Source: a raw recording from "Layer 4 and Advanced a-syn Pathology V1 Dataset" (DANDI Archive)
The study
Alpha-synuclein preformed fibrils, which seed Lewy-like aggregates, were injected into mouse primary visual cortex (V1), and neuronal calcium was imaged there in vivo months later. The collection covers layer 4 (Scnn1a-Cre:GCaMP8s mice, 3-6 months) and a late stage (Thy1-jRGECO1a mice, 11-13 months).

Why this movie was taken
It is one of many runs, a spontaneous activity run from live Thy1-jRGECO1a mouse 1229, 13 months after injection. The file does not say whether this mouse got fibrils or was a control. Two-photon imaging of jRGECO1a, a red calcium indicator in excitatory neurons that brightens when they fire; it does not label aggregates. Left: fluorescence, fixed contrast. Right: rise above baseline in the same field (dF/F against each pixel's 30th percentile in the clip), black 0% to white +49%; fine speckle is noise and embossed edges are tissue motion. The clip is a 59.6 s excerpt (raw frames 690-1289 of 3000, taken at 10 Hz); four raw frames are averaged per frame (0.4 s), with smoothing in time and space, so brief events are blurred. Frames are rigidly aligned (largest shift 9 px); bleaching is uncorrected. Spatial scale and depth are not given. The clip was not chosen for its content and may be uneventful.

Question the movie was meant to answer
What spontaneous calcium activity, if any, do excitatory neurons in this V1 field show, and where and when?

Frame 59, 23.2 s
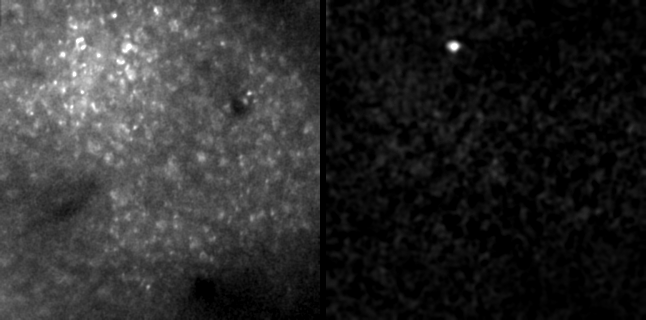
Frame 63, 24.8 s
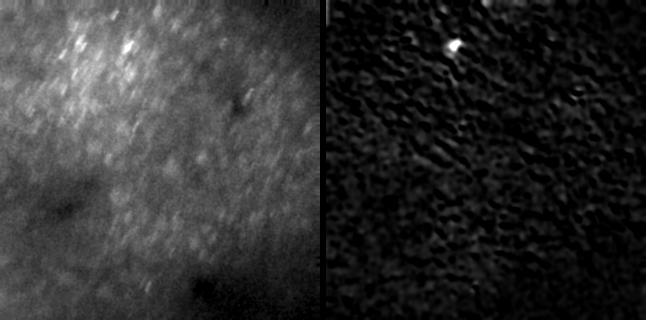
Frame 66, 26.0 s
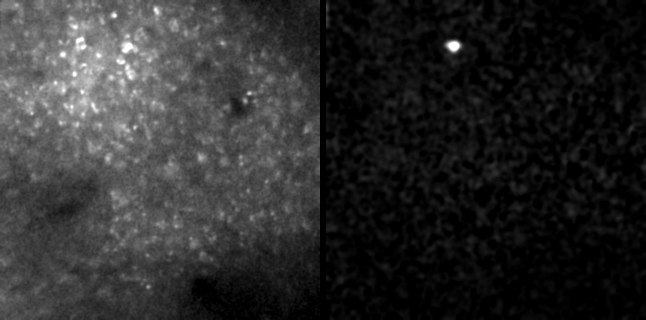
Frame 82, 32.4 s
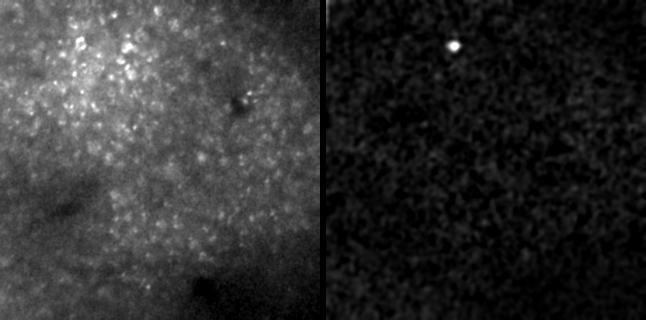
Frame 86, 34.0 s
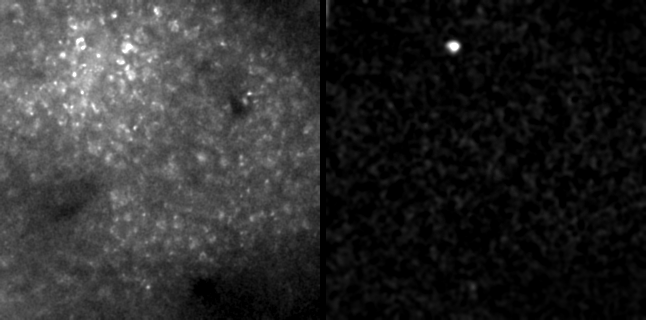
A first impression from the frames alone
One neuron or neuronal compartment switches on within about 0.8 s and stays bright for at least 37 s. Seen: the site is at baseline to 22.0 s, lifts at 22.4 s, passes the +49% display ceiling by 23.2 s, peaks near 26 s and is still near the ceiling at 59.6 s, with its unclipped rim about a third lower. The pixel baseline (30th percentile) falls within the dark period before onset, so the rise does not come from the normalisation. It persists through two movements and through a return of nearby puncta almost to their earlier pattern at 29-31 s. Known: jRGECO1a fades within about a second after a brief burst in cortical excitatory cells. Inference: prolonged firing, a plateau-like depolarisation, or failed calcium clearance in a stressed, light-damaged or dying cell. An independently moving bright object, such as an age-pigment or lysosomal body or a loaded microglial process, is also possible. My notes record a similar rise in another mouse of the collection (1127), so it may recur.

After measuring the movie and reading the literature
One neuron lights up and stays lit
In one 60-second clip from an aged mouse's visual cortex, a cell-sized spot of calcium signal rose within about a second and was still bright when the clip ended 37 seconds later; similar events appeared in 2 of 5 other clips, and in one of those the lit object is clearly a neuron, but the cause is untested.

What could not be tested comes first: the end of the event, its cause, the cell's fate, fibril status and laser exposure. Only a 60 s averaged excerpt is available.

What is seen is solid. In an aged mouse's visual cortex one spot is at baseline until 22.0 s, rises over about a second, and is still bright at the end, 37 s later. Its centre is clipped by the display; its unclipped rim rises 35% and ends 21-26% up. The next sustained ON step in the field is ten times smaller. The nearby texture is unchanged (0.932 before, 0.930 across the step; random places change equally), so a focus change is unlikely. Strong movement blur follows the rise, although sharpness begins to fall around onset. Averaging cannot create such a step.

Similar events occur in 2 of 5 other clips: 3 of 6 clips and 3 of 4 mice in all, one each. The same detector recovered every injected step, on or off, in every clip, so the three clips without one truly lack one in their minute. The best case is mouse 1161: a cell body with attached processes that brighten together. Process pixels chosen on later frames rise by 7-12 baseline SD at onset, against at most 3.3 in about 180 control positions. That is a neuron. The main object is called a neuron by likeness and size (9.6 px; active cells 7.6-10.5 px), not by its own shape. Mouse 1127 is the weakest case, because its neighbourhood changes somewhat and its focus later shifts.

Ordinary spiking clears quickly: half-decay in these lines is 110-180 ms, and cells in the same mouse two months earlier recovered in 1-4 s. A plateau therefore means calcium stayed high, from continued firing, failed clearance, depolarisation block or injury, including laser injury. I cannot choose between these.

Evidence against a stronger story: three ON and no matched OFF events are compatible with chance (p=0.125); the 1161 nucleus test failed; body and process fluctuations agree only modestly; and all onsets fall at 20-27 s of their clips, so selection of windows cannot be excluded.

The nearest paper opened describes rare neurons with mitochondrial calcium overload that died within a day in an Alzheimer model. Left as new is the abrupt onset caught live. A fibril-seeding study reports unaltered transient kinetics. No paper for this dataset was found, and ten searches are weak evidence of absence.

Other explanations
IDENTITY OF THE MAIN EVENT (sums with 75% neuron): moving autofluorescent or lysosomal body, or a glial process, about 15% (for: field full of bright puncta, jRGECO1a accumulates in lysosomes; against: no travel, soma size); focus change, about 5% (against: local and wide texture unchanged); other, including display or splice artefact, about 5% (against: raw rise, baseline before onset, no duplicate frames). 1127 is less secure: its local texture change (-0.009) is lower than at 92.5% of random places, its background rises about 10%, and a real focus shift follows at frames 101-105. 1161 also has a low local correlation (-0.009, lower than at 95% of random places), perhaps because its own processes lit up (inference). CAUSE, if neuronal calcium (rough guesses, none tested): disease- or age-related failed clearance, depolarisation block or dying cell, about 35%; laser or window injury, about 30% (published photodamage glow is gradual; a sudden damage-triggered calcium entry is not excluded); continuous firing in a healthy cell, about 30%; other, 5%.

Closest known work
Nearest opened: PMC7328672, single neurons in APP/PS1 mice with high mitochondrial calcium that died within 24 h; it also cites high cytosolic calcium. Same: rare single neurons with persistently high calcium in a disease model in vivo. Differs: Alzheimer model, mitochondrial sensor, state rather than onset. Left as new: the roughly 1 s onset caught live, in late-stage mice of a synuclein-fibril collection (group unknown). PMC8643497 (opened): fibril-seeded mice, S1, 9 months; more and larger transients, kinetics unaltered; sliding-percentile baseline over 1000 frames could remove long plateaus (inference). PMC8651654 (opened): persistent hyperactivity over weeks; filled cells excluded. PMC11733020 (opened): aggregate-bearing neurons hyperexcitable in patch recordings. PMC6181368 (opened): same indicator mice, fast decay, lysosomal accumulation. PMC4208781 (opened): gradual photodamage fluorescence. PMC11507930 (abstract only): loss of inclusion-bearing cortical neurons, no calcium.

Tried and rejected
Against or limiting: (1) ON-only is weak: 3 ON and 0 matched OFF has one-sided p=0.125 even at equal rates (inference), so 'never switches off' is not claimed. OFF sites above 0.1: 1127 (0.171, during its focus shift), 1229 at 11 months (0.106), mouse 1181 (0.107); none in the other three movies; 1127 also has two ON sites at its shift (0.215, 0.167), treated as artefact. (2) Main and 1127 processes not accepted: main pixels overshoot to 2.9 with the movement; 1127 pixels are not connected to the soma, rise late, and are accompanied by 4 negative pixels. (3) Nuclear sparing in 1161 is by eye: the measured darkest pixel fell at the edge of the search box and the ratio reached 1.0 at frame 130, so the test failed. (4) Soma-process fluctuation correlation only 0.14, -0.20 and 0.43. (5) Same site in other runs of mouse 1229 not testable: no registration found (peak at most 5.8 SD over rotations and mirroring; same-field control 39 SD). (6) Averaging: four-frame means and 1-2-1 smoothing can broaden the onset and hide spike steps but cannot make a 37 s step; the percentile baseline affects only the right panel. Excerpting can hide the end, and all three onsets fall at 20-27 s of their clips, so window selection is possible and no rate is given.

